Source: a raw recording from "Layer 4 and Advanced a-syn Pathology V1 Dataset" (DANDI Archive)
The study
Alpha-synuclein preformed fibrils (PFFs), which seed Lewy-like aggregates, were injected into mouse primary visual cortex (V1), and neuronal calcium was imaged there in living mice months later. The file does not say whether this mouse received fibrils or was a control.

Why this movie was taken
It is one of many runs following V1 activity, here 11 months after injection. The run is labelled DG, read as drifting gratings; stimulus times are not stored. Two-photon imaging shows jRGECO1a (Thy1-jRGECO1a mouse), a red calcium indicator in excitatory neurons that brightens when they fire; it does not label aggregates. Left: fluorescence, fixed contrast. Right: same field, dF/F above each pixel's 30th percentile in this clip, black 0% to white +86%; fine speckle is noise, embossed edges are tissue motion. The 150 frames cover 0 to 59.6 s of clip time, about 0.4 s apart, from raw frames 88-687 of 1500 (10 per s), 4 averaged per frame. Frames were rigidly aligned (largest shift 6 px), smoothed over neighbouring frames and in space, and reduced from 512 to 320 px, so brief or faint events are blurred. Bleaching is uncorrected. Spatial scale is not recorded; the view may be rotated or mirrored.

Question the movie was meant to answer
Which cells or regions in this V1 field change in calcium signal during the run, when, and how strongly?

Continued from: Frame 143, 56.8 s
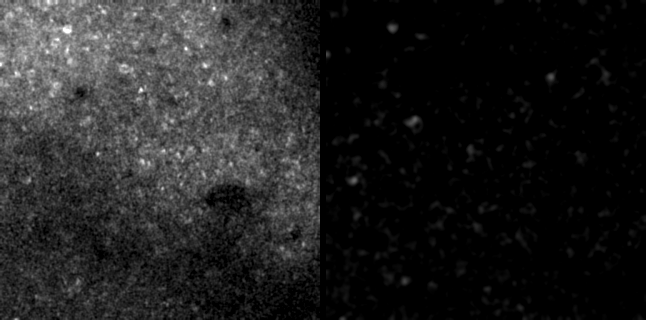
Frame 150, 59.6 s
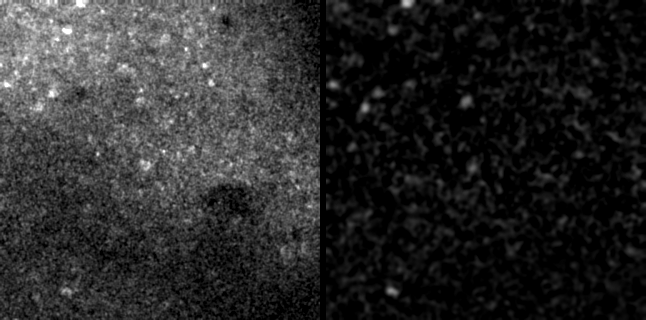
The network stays almost silent, then single neurons fire as a new shared response begins. Calcium is at its lowest at 57.2 s, and at 57.6 s only two modest sites in the field above the large vessel are active. By 58.4 s a neuron at the margin farthest from that vessel is near the top of the scale with neuropil still low, so it probably fired a burst under cell-specific or local drive. It holds to 58.8 s, dims at 59.2 s and is weak by 59.6 s, a stepwise fall that fits its spiking tapering off.

As it fades, its neighbour near a small dark gap gains calcium, along with a lower-margin cell from 58.8 s and a mid-field cell by 59.6 s. These first three also led the response at about 19 s, so the early group is probably firing again. Neuropil meanwhile climbs steadily, by about 8% of its resting level between 57.2 and 59.6 s. This is probably the rising edge of the next response, due on the 4 s cycle at about 60 s, but the clip ends before its crest. The broad graininess at 59.6 s partly reflects less smoothing at the clip's end, but grain does not raise the average signal.

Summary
Excitatory neurons in V1 combine shared thalamic and local input with their own tuning. Spiking admits calcium, which brightens jRGECO1a, and the signal falls as calcium is cleared. Here, quiet periods alternate with brief population responses on a regular cycle of 4.0 s. Neuropil calcium crests near 4.0, 8.0, 12.0, 16.0, 20.0, 24.0, 28.0, 32.0, 36.0, 40.0, 44.0, 48.4, 52.4 and 56.0 s, and is rising again at 59.6 s. Most crests are 7–21% above rest, the largest at 12.0 s; those at 44.0, 48.4 and 56.0 s are only a few per cent. Extra crests fall at 9.2 and 50.4 s. The same period of about 4 s appears in other runs of this dataset, including other mice, as a shared grating protocol would produce.

Each response recruits a sparse, changing set of neurons. An early group, notably a lower-margin pair and a cell beyond the vessel, fires about half to one second before the crests at 20, 28 and 36 s and partly before others. A few cells join nearly every cycle. Individual cells outlast shared drive, as at 10 and 53 s, or fire without it, as at 45.6 and 58.4 s.

At about 10.8–14 and 50–55 s the resting tissue structure changes, and in the second episode the brain clearly slides sideways. The mouse probably moved. Elsewhere the structure is steady, so focus drift explains little of the turnover.

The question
The movie answers this well for when and where, less well for how strongly. Neuropil changes modestly across much of the patch, on the 4 s cycle. Compact sites, many probably somata, change most, several reaching the scale limit of +86%, so their true peaks are unknown. The largest and longest activity, at 10–14 and 50–53 s, includes the margin neuron beside the large vessel, the upper-middle neuron and an upper pair. The patch is nearly silent at 22, 30, 38 and 57 s.

The movie cannot establish grating tuning, because stimulus times are missing, or any effect of fibrils, because treatment is unknown. Adaptation, inhibition or stimulus offset could end the responses. Resting signal between responses falls by roughly 5% over the run, so bleaching or falling activity limits comparisons of strength.

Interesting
1. Touching neurons beside the small upper gap fire in sequence: the lower peaks before the upper, by 0.4–1.6 s, in seven of the eleven cycles from 4 to 44 s, with two ties and two reversals. Different tuning, a local connection or inhibition could do this. Confidence is moderate. Aligned gratings and paired recordings would test it.

2. The two episodes of tissue displacement start about 40 s apart and share many of the same long-active cells in a similar order. Locomotion raises V1 pyramidal responses in other mice (PMC5030095), so arousal could amplify them; a changed plane or a stimulus sequence repeating after ten cycles could also contribute. I am confident of the recurrence but not its cause. Running and pupil records, the stimulus log and volumetric imaging would separate these.

3. Some puncta, including one in the upper field, stay bright from 0.0 to 59.6 s with little dF/F. They are probably indicator in lysosomes, known for jRGECO1a (PMC4846379), or age-related lipofuscin, and could mark altered protein clearance; confidence in their identity is low. Spectral imaging, indicator-free littermates and later staining for LAMP1 and phosphorylated alpha-synuclein would distinguish these.

